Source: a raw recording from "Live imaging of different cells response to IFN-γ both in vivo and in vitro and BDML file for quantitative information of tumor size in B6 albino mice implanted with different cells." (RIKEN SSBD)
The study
Mouse tumour lines carry an interferon sensing probe, filmed in culture and in mice. Here IFN-gamma-responsive GAS elements drive mCherry-Akaluc luciferase in BrafV600E melanoma cells implanted subcutaneously in B6 albino mice. Knockouts (Ifngr1, IFN-gamma receptor; Gnaq, Gq alpha subunit) are in the implanted cells, not the hosts.

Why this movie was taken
One of repeated sessions on successive days, so movies of a cohort are not independent; this is day 4 after implantation. A second day-4 movie with the same layout is listed; its relation to this one is not stated. Anaesthetised mice lie in two rows: upper, parental (left) and Gnaq-/- (right); lower, Ifngr1-/- (left) and double knockout (right). Sides are inferred, probably three positions each. Left panel: lit reference, where strong luminescence can show. Right: luminescence, black-red-yellow-white, square-root scale, fixed contrast, baseline-subtracted and lightly smoothed. 109 frames 30 s apart, 0 to 53.9 min; frames 11-18 are black (pause, 4.5-8.9 min). AkaLumine-HCl was injected intraperitoneally at about 5 min, inferred to be in the pause. Change over minutes mainly reflects substrate supply; brightness also depends on tumour size and depth. Nominally 500 µm per pixel, unverified.

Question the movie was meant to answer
Where and when does luminescence appear after substrate injection, and does it differ between positions carrying different genotypes?

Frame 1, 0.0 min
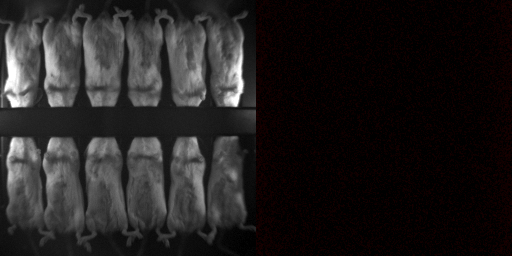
Twelve anaesthetised mice, six per row, lie with their heads toward the central bar and hind feet outward, each position probably carrying a young subcutaneous BrafV600E melanoma. The host supplies the cytokine and the implanted cells sense it. In such tumours, NK cells and T cells are the usual sources of IFN-gamma, which binds its receptor on tumour cells and activates JAK1/2. Phosphorylated STAT1 dimers then enter the nucleus and bind the GAS elements, here driving mCherry-Akaluc. Ifngr1-/- cells lack the ligand-binding receptor chain, so they should stay near basal reporter expression even in a host making IFN-gamma. Gnaq-/- cells lack Gq alpha, which normally links some surface receptors to phospholipase C and calcium; the comparison asks whether its loss alters the response, and the double knockout whether any effect needs IFN-gamma sensing.

Akaluc makes light only when it oxidises AkaLumine, using ATP and oxygen. The substrate has not yet been given, and no position shows luminescence above faint, scattered noise. This darkness fits an enzyme without fuel, although the baseline subtraction would also remove any steady glow; it cannot tell whether the tumours have already responded to IFN-gamma. Injection will reveal Akaluc accumulated over preceding hours, filtered by substrate delivery, tumour size and depth.

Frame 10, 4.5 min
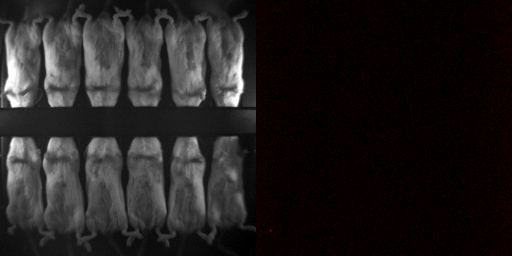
The tumours stay dark through the last minutes before substrate, as expected while any Akaluc they hold has no AkaLumine to oxidise. No position in either row builds a signal above the scattered noise, and the mice keep their posture under anaesthesia. If these animals were injected in an earlier daily session, a weak steady glow from leftover substrate could have been removed with the baseline, but nothing is rising now, so any light that builds later can be credited to the new dose.

A single speck at the rump of the outermost lower-row mouse, on the presumed Ifngr1-/- side, appears only at 4.5 min and is probably a detector or cosmic-ray hit; a tumour supplied with substrate should glow as a broader, persistent patch. It is no evidence of reporter activity in receptor-deficient cells. All genotypes therefore enter the injection pause from the same dark baseline, which says nothing yet about how much IFN-gamma their cells have sensed.

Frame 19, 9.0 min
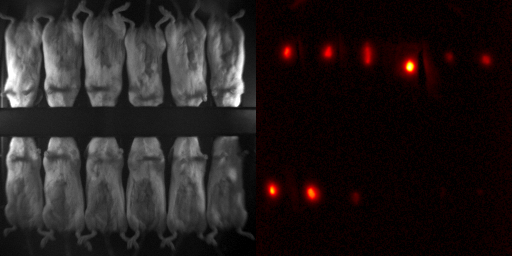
AkaLumine has probably passed from the peritoneum into the blood and reached the tumours during the pause, so Akaluc already stored in the melanoma cells now makes light. Compact flank patches have replaced the dark baseline. Making new reporter takes hours, so this jump reports substrate arrival, not a fresh IFN-gamma response.

All six upper-row positions glow. The three presumed parental tumours are similarly bright, while the Gnaq-/- positions include the brightest tumour of all and two dimmer ones. In the lower row, two presumed Ifngr1-/- tumours are strong and the third faint; the double-knockout positions are dark or barely detectable.

The strong Ifngr1-/- signals weaken my expectation of near-basal expression: type I interferon acting through STAT1, leaky expression, larger tumours or a misassigned layout could explain them. Uptake may still be rising and injection timing may differ, so genotype ranking is premature. Faint streaks along the flanks beside the brighter tumours, strongest next to the repositioned fourth upper mouse, are most likely tumour light scattered off neighbouring fur, not extra tumour cells.

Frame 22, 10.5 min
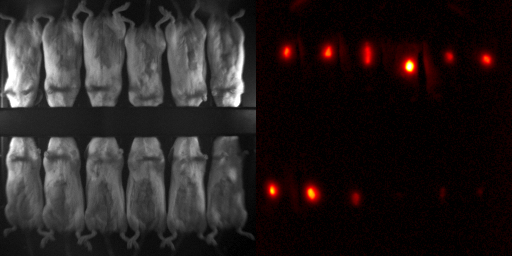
AkaLumine is still filling nearly all the tumours, so more of their existing Akaluc is being put to work. In these 90 s the two dimmer Gnaq-/- tumours gain about fourfold and the faint third presumed Ifngr1-/- tumour more than threefold. The earlier tumours rise too: the second and third parental by about 100% and 70%, the second presumed Ifngr1-/- and the brightest Gnaq-/- by at least 40% (the latter's core reaches the display ceiling), and the first parental by about 30%. Only the first presumed Ifngr1-/- tumour, up 13%, is already slowing. Ninety seconds is too short for new GAS-driven transcription and translation to explain such rises.

Weak, persistent flank patches now emerge at the outer two double-knockout positions, with only a trace at the inner one. These tumours probably hold some Akaluc, from leaky or IFN-gamma-independent expression, but their low light could also mean few cells or late delivery.

The fastest relative gains lie toward one end of both rows, as sequential injection across the mice could produce. Because genotype follows position, delivery time is confounded with genotype, and the 9.0 min ranking understated the dimmer tumours.

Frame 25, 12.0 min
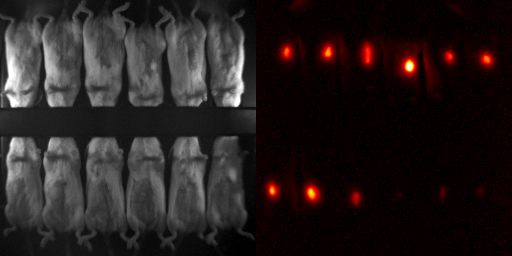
The tumours are now at different stages of the same substrate wave. The first presumed Ifngr1-/- tumour reached its maximum near 11 min and has begun to dim, and the brightest Gnaq-/- tumour is at its maximum, so AkaLumine reaching their Akaluc has stopped increasing. The others are still filling: over 90 s the middle Gnaq-/- tumour doubles, the outermost gains over a third, the third presumed Ifngr1-/- tumour gains about 80%, and the second and third parental tumours gain a third each. AkaLumine saturates luciferase at low concentration in other work (PMC4911627, PMC8803776), but tumours still brightening this fast are not yet saturated.

The double-knockout tumours rise as well, by roughly a third to twofold, from a very low start. The inner one keeps a faint smear in the same place through these frames, close to noise but probably real. Delivery therefore reaches all three, and less reporter or fewer cells fits their low light better than late delivery alone. The third parental tumour keeps its elongated glow along the body axis, probably because its cells were deposited along the needle track.

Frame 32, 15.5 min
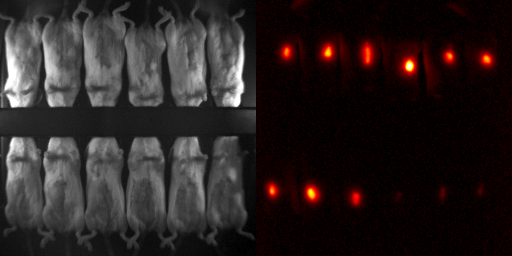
The tumours have split into those losing substrate and those still gaining it. Over these 3.5 min the first presumed Ifngr1-/- tumour dims by about 14% and the brightest Gnaq-/- tumour by at least 8%, its core still at the display ceiling; AkaLumine is probably already leaving them faster than it arrives. The third presumed Ifngr1-/- tumour meanwhile doubles, the middle Gnaq-/- tumour gains about 80%, the outermost Gnaq-/- and the second and third parental tumours about 30%, and the first parental about 14%. The second presumed Ifngr1-/- tumour, up 9%, is close to its top. Filling is not finished, so brightness ranks still partly report delivery time.

A small faint projection has appeared on the hind-end side of the middle Gnaq-/- tumour as that tumour filled. A minor cell deposit beside the main mass could explain it.

All three double-knockout tumours also brighten, the inner one now a repeated weak patch, but they remain far below the others. Because presumed Ifngr1-/- tumours glow strongly, receptor loss alone does not readily explain this dimness; Gnaq loss combined with it, poorer engraftment or a misassigned layout remain possible.

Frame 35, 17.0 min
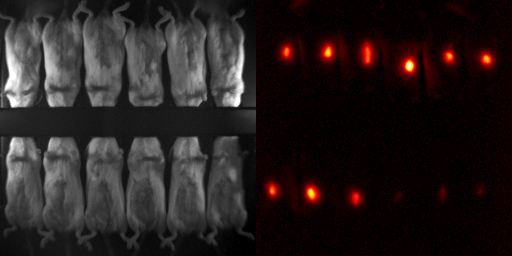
Substrate keeps flowing into the slower tumours while it drains from the earliest ones. Over these 90 s the middle Gnaq-/- and third presumed Ifngr1-/- tumours gain about 17% each, the outermost Gnaq-/- about 10%, and the second and third parental about 6%. The first parental and second presumed Ifngr1-/- tumours gain about 2%, so they are nearly at their tops. The first presumed Ifngr1-/- and the brightest Gnaq-/- tumours lose about 5% and 7%. Rising and falling neighbours under the same anaesthesia argue against one shared drop in temperature or camera response and fit a separate delivery curve in each mouse.

The three presumed double-knockout tumours keep their weak patches, the inner one still gaining slightly near the noise limit. This supports a little active Akaluc there, but does not show whether each cell holds less reporter or fewer cells engrafted. Positions are still not at matching points of their substrate curves, and the comparison cannot separate IFN-gamma sensing from basal expression, tumour size or depth.

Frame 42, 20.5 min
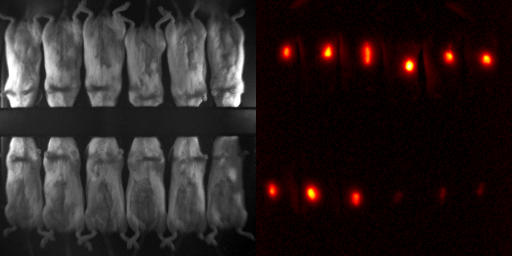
The tumours turn over from filling to clearance one after another, about 15 min after the inferred injection. The second presumed Ifngr1-/- tumour peaks near 18 min, the first parental near 19 min and the second parental near 20.5 min. The first presumed Ifngr1-/- and brightest Gnaq-/- tumours, which filled earliest, fall by a further 13% and 15%, while the third presumed Ifngr1-/- gains nearly 30%, the two smaller Gnaq-/- about 16% each and the third parental 11%. AkaLumine leaving the early tumours can explain their loss; GAS-driven reporter turnover would not be expected to act this fast.

The two smaller Gnaq-/- signals now sit within the parental range. These positions give no consistent sign that losing Gq alpha alone changes reporter output, although unequal tumour size or depth could hide an effect.

The three presumed double-knockout tumours remain weak in the same places. The middle one has passed its top while the other two still gain slowly, so substrate is reaching them; less Akaluc per cell or fewer surviving cells remains more plausible than slow delivery.

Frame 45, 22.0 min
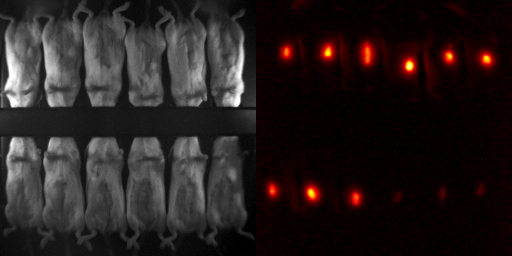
Gains and losses are now small, with the group near its overall maximum about 17 min after the inferred injection. Over these 90 s the parental tumours and the two smaller Gnaq-/- tumours move by no more than 2-3%, as AkaLumine delivery roughly balances consumption and clearance in them. The first presumed Ifngr1-/- and brightest Gnaq-/- tumours each lose another 5-6%, continuing a clear early decline, and the second presumed Ifngr1-/- loses about 3%. The third presumed Ifngr1-/- tumour still gains about 6%.

The three presumed double-knockout tumours keep their weak patches, the inner one still near the noise limit. Their near-steadiness adds no new evidence on whether they hold less Akaluc per cell or simply fewer cells.

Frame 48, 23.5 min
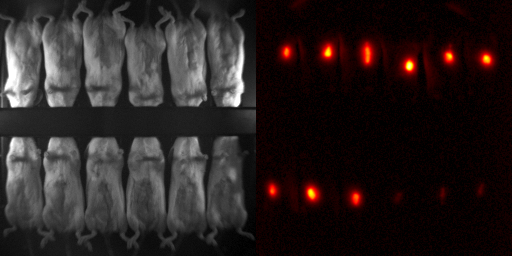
The parental and the two smaller Gnaq-/- tumours hold within about 2% over these 90 s, close to the tops of their substrate curves, while the earliest-filling tumours keep dimming. The first presumed Ifngr1-/- and the brightest Gnaq-/- tumours lose about 5% each, so in them AkaLumine is cleared faster than it is resupplied. The middle Gnaq-/- tumour reaches its maximum near 23 min. The presumed double-knockout tumours keep their weak patches, the middle one fading slightly.

The third presumed Ifngr1-/- tumour, faint at 9.0 min, is still gaining and now gives about 30% more total light than the first, having overtaken it near 20.5 min. Its early dimness was therefore mainly slow filling. All three presumed Ifngr1-/- positions contain active Akaluc, in roughly the parental range. If the layout is right, much of this day-4 light probably does not require tumour-cell IFN-gamma sensing, and may come from basal expression or other STAT1-activating signals, although unequal tumour size could hide a receptor effect.

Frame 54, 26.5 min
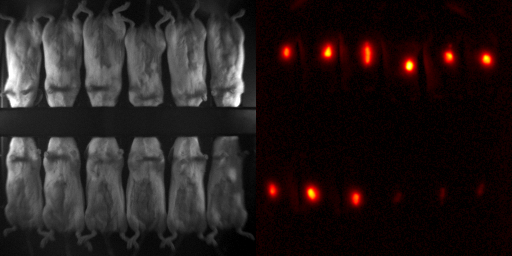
More tumours now lose light than gain it, about 21 min after the inferred injection, so clearance of AkaLumine is overtaking its resupply. Over these 3 min the brightest Gnaq-/- tumour loses 9%, the first two presumed Ifngr1-/- tumours 6-8%, and the first two parental and middle Gnaq-/- tumours 3-5%. The outermost Gnaq-/- tumour is at its top, and the third parental and third presumed Ifngr1-/- tumours still hold or gain slightly. The first presumed Ifngr1-/- tumour has fallen by over 40% since its 11 min maximum, which argues against saturation of its Akaluc. The presumed double-knockout patches stay weak.

The overlap of parental and presumed Ifngr1-/- tumours could partly reflect timing. Primed T cells often need days to infiltrate tumours in large numbers, so IFN-gamma may still be scarce here and the parental signal largely basal. That is a guess: this session shows neither T cells nor cytokine. It would also leave the double-knockout dimness unexplained, with fewer cells or lower basal reporter expression still possible.

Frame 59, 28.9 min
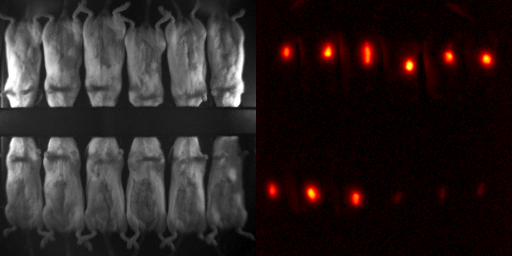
The last tumours reach their tops and the rest dim, about 24 min after the inferred injection. The third parental and third presumed Ifngr1-/- tumours peak near 28 min, while the other parental, Gnaq-/- and presumed Ifngr1-/- tumours lose about 3-6% over these 2.5 min, the brightest Gnaq-/- tumour most. The shared direction points to AkaLumine clearing from blood and tissue; 2.5 min is too short to infer a change in GAS-driven reporter production. Among the double-knockout tumours only the inner one has not begun to fade.

Relative standing is shifting slowly: the brightest Gnaq-/- tumour still leads, but by much less than at 12 min. Parental, Gnaq-/- and presumed Ifngr1-/- tumours overlap in brightness, and the presumed double-knockout tumours remain at least twenty times dimmer. So large a gap fits a lasting difference in total active Akaluc or tumour depth, but cannot separate reporter per cell from cell number.

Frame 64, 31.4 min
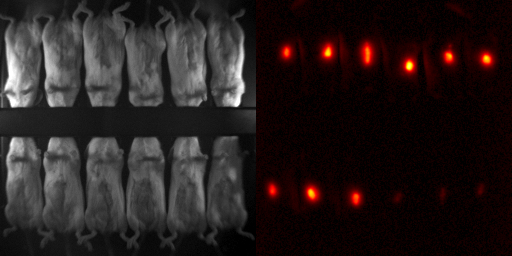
All nine bright tumours are now dimming about 26 min after the inferred injection, as AkaLumine clears faster than the peritoneum resupplies it. Over these 2.5 min the parental tumours lose 3-5%, the Gnaq-/- tumours 4-6%, including the brightest, and the first two presumed Ifngr1-/- tumours 11% and 7%. The third presumed Ifngr1-/- tumour also drops about 11%, although it fluctuates more than the others.

Dimming in both parental and receptor-deficient tumours fits falling substrate better than a change in IFN-gamma signalling, although declining perfusion or body temperature under anaesthesia could contribute. Fully saturated Akaluc would barely respond to a modest substrate loss, so this fall argues against saturation. The weak double-knockout patches are level, and the genotype comparison is unchanged.

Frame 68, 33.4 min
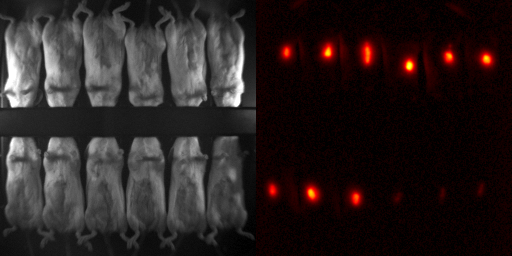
The tumours keep dimming over these 2 min, about 28 min after the inferred injection, as AkaLumine supply to their Akaluc continues to fall. The first presumed Ifngr1-/- tumour loses about 8%, the first parental and second presumed Ifngr1-/- 5-6%, the brightest and middle Gnaq-/- about 4%, and the remaining tumours 2-3%. The tumours that filled early lose light fastest, as expected if they are further along the same substrate curve. Substrate still draining from the peritoneum, or retained in tissue, may slow the loss in the later ones.

The middle and outermost presumed double-knockout patches also fade, and the inner one stays near the noise limit. Their gap from the other tumours remains very large, as expected if the amount of active Akaluc, cell number or depth sets it rather than delivery time.

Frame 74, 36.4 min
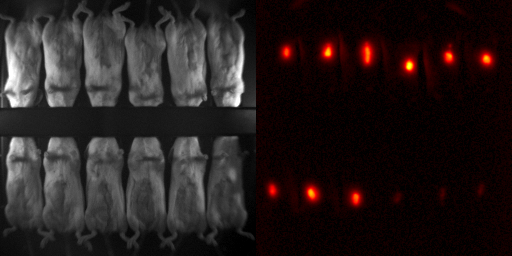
Substrate clearance continues about 31 min after the inferred injection: over these 3 min the first two parental, the brightest and middle Gnaq-/- and the first two presumed Ifngr1-/- tumours each lose 5-8%, and the outermost Gnaq-/- about 12%. The third parental tumour holds, and the third presumed Ifngr1-/- fluctuates without a clear trend. Tumours that filled late thus do not all clear alike, so local perfusion or retention probably matters as well as injection time.

The small satellite on the hind-end side of the middle Gnaq-/- tumour, a faint projection since about 15 min, now stands out more. It brightens slightly while the main tumour dims, so it is not just glare from the main mass. A tiny cell deposit supplied more slowly, or uncovered by a slight shift of skin or fur, could explain this; two minutes is too short for tumour spread or new GAS-driven Akaluc.

The three presumed double-knockout patches stay weak and in place, leaving the genotype comparison unchanged.

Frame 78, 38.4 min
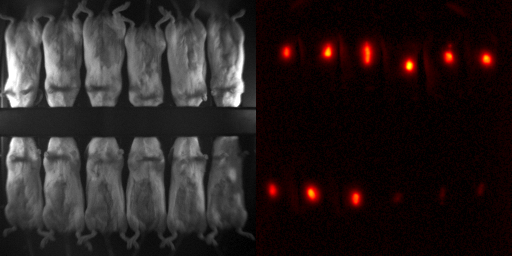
Every bright tumour loses a little more light about 33 min after the inferred injection, as residual AkaLumine supply fails to match consumption and clearance. Over these 2 min the first two presumed Ifngr1-/- tumours and the brightest Gnaq-/- tumour fall by 5-7%, and the other parental and Gnaq-/- tumours by 3-4%. The faster loss in these early-filling tumours fits their being further along the substrate curve, whichever genotype they carry.

The satellite on the hind-end side of the middle Gnaq-/- tumour remains in every frame in a fixed position and holds its light while the main tumour fades. That makes a small, separately supplied cell deposit more plausible than a passing detector event. The three presumed double-knockout tumours keep their weak patches, so the session still shows a lasting difference in total light there without revealing whether cell number or Akaluc per cell causes it.

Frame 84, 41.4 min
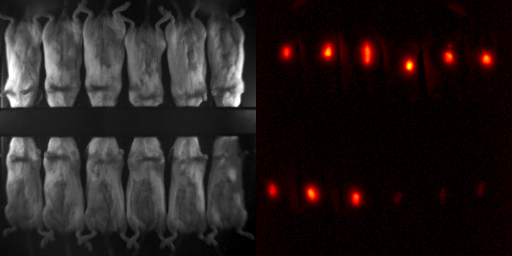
The tumours dim clearly over these 3 min, about 36 min after the inferred injection, with AkaLumine supply to their Akaluc still falling. The first parental and the outermost Gnaq-/- tumours lose about 10%, the brightest and middle Gnaq-/- and all three presumed Ifngr1-/- tumours 7-8%, and the second parental 4%. The third parental tumour, among the last to peak, loses under 2%. The double-knockout patches fade in step, by about 10%, as expected if their little Akaluc shares the same falling substrate.

The satellite beside the middle Gnaq-/- tumour stays fixed and begins to fade slightly, still compatible with a tiny separate cell deposit. Parental, Gnaq-/- and presumed Ifngr1-/- tumours continue to overlap in brightness, with the presumed double-knockout tumours far weaker. Because each tumour is at its own point on a falling curve, ranking by a single time point would mix delivery with reporter content; peak light is a fairer measure, though it still depends on cell number and depth.

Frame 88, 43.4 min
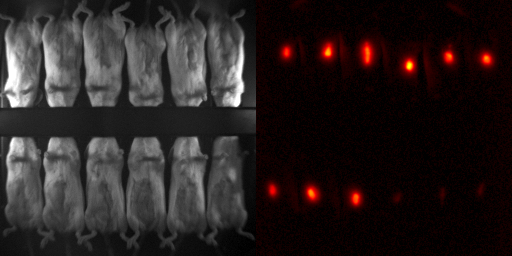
Most tumours continue to dim as AkaLumine clears, about 38 min after the inferred injection. Over these 2 min the outermost Gnaq-/- tumour loses about 10%, the second presumed Ifngr1-/- about 7%, and the first two parental, middle Gnaq-/- and first presumed Ifngr1-/- tumours about 4%. The third parental loses 2%, the brightest Gnaq-/- tumour pauses, and the third presumed Ifngr1-/- fluctuates upward. The three presumed double-knockout tumours stay weak in the same places, which leaves the genotype comparison as it was.

The satellite beside the middle Gnaq-/- tumour loses about a third of its light at 43.4 min but does not disappear, while the main tumour changes little. A separate cell deposit should not lose its light within 30 s, so a slight shift of skin or fur, or noise in so faint a signal, would fit this single frame better than a change in its cells.

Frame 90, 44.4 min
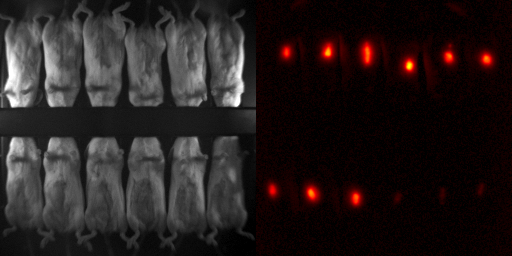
Over this single minute the tumours change little, about 39 min after the inferred injection: most lose 0-3%, which continues the slow fall in AkaLumine supply but is close to flicker on its own. The third presumed Ifngr1-/- tumour again varies more than the rest. The three presumed double-knockout tumours remain weak in the same places, and the genotype comparison is unchanged.

The satellite on the hind-end side of the middle Gnaq-/- tumour is back to its earlier strength at 43.9 and 44.4 min, so its dip at 43.4 min did not last. A signal this faint can dip for one frame without its cells losing Akaluc activity. A small cell deposit beside the main mass remains plausible; a fixed detector effect is less likely, because the satellite grew only after substrate arrived.

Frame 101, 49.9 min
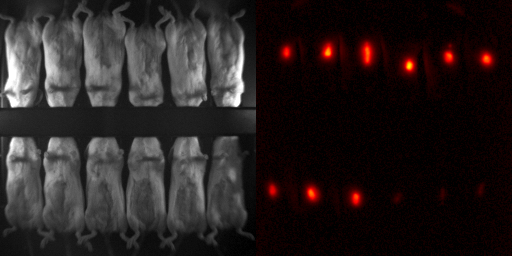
The tumours dim further over these 5.5 min, about 45 min after the inferred injection, as AkaLumine continues to clear. The first two presumed Ifngr1-/- tumours lose about 14%, the first parental and the brightest and middle Gnaq-/- tumours 10-11%, the outermost Gnaq-/- and second parental 7%, and the third parental only 5%. The double-knockout patches fade by about 10%. At their recent rates the light would halve in roughly 25 min in the fastest tumours and over an hour in the slowest; serum AkaLumine halved in about 40 min in other mice (PMC4911627), so clearance from the blood is a sufficient main cause. Different speeds suggest that peritoneal resupply, tumour perfusion or tissue retention differs between mice.

The satellite beside the middle Gnaq-/- tumour persists in the same place, its origin still open. A lone speck near the central bar at 48.9 min is gone by 49.9 min and is probably a detector hit, not melanoma cells. The double-knockout tumours remain far weaker than the others, leaving the genotype comparison unchanged.

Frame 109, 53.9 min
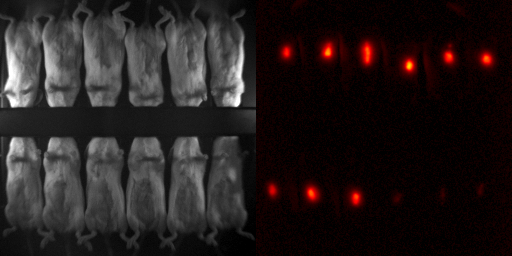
The tumours finish the session in a clear substrate-clearance phase, about 49 min after the inferred injection. Over these last 4 min the first two presumed Ifngr1-/- and the brightest Gnaq-/- tumours lose 8-9%, and the parental and other Gnaq-/- tumours 4-6%. From their own maxima, the first presumed Ifngr1-/- tumour has lost about three quarters of its light and the brightest Gnaq-/- tumour two thirds, while the third parental has lost only a fifth. The satellite beside the middle Gnaq-/- tumour persists, its origin still open.

The genotype pattern keeps its outline: parental, Gnaq-/- and presumed Ifngr1-/- tumours overlap, while the three presumed double-knockout tumours make at least twenty times less light. If the layout is right, this day-4 light gives no clear sign of IFN-gamma sensing. Knockout lines can also differ in reporter copy number or basal expression, which could explain the dim group without a combined effect of Ifngr1 and Gnaq loss. Later sessions could test this: if IFN-gamma rises, parental tumours should gain light per cell and Ifngr1-/- tumours should not.

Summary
Host IFN-gamma should act through its receptor and STAT1 on the GAS elements, making melanoma cells accumulate Akaluc over hours. Akaluc then needs AkaLumine, ATP and oxygen to make light, so changes over minutes mainly report substrate supply. All twelve positions were dark until the pause (0-4.5 min). At 9.0 min, six upper and three lower tumours already glowed, and nearly all were still rising; three weak double-knockout patches then emerged.

There was no shared plateau. Each tumour rose, peaked and declined on its own schedule. The first presumed Ifngr1-/- and the brightest Gnaq-/- tumours peaked at 11-12 min and ended about 73% and at least 67% lower. The second presumed Ifngr1-/- and the first two parental tumours peaked at 18-21 min, the two smaller Gnaq-/- tumours at 23-27 min, and the third parental and third presumed Ifngr1-/- tumours near 28 min; the last two ended only 20-26% lower. From about 30 min all nine bright tumours were declining, apart from fluctuation. AkaLumine clearance is the likely main cause, although falling perfusion or temperature could contribute.

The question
The movie answers this partly. Where and when are clear, except for onset: compact flank signals are absent at 4.5 min and present at 9.0 min, so they began within the pause. Positions differ clearly in one respect: the three presumed double-knockout tumours make at least twenty times less light than any other from 15.5 min on. Parental, Gnaq-/- and presumed Ifngr1-/- tumours overlap, with one Gnaq-/- tumour the brightest at its peak. Attribution to genotype is not established. The layout is inferred, there are probably three mice per group, and cell number, depth and basal reporter expression are unmeasured. In the other day-4 session the double-knockout positions overlap the dimmest presumed Ifngr1-/- one, so the size of the gap is not consistent. IFN-gamma sensing is not demonstrated.

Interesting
1. Presumed Ifngr1-/- tumours glow in the parental range while double knockouts are dim. In the July day-2 session the double-knockout positions are already at least sixfold below the rest, so the difference probably arises early, as lower basal reporter or poorer engraftment would predict. The contrast is clear, its cause uncertain. Test: confirm the layout, measure Akaluc per cell with and without IFN-gamma in culture, weigh tumours, and block IFN-gamma or type I receptors in mice.

2. Tumours that fill early tend to peak early and dim most, so the ranking depends on when it is read: the third presumed Ifngr1-/- tumour overtakes the first near 20.5 min. Injection order or tumour vessels may set this. The trend is firm, its cause less so. Test: compare each tumour's peak, randomise injection order, and image a perfusion tracer.

3. The middle Gnaq-/- tumour has a faint satellite, a projection by about 15 min that strengthens until about 38 min while the main tumour is already fading. It could be a separate, slowly supplied cell deposit; a similar spot lies beside the tumour at this position in the day-2 and day-5 sessions. Confidence is moderate, because skin or fur could shape it. Test: reposition and re-image the mouse, then section for mCherry.

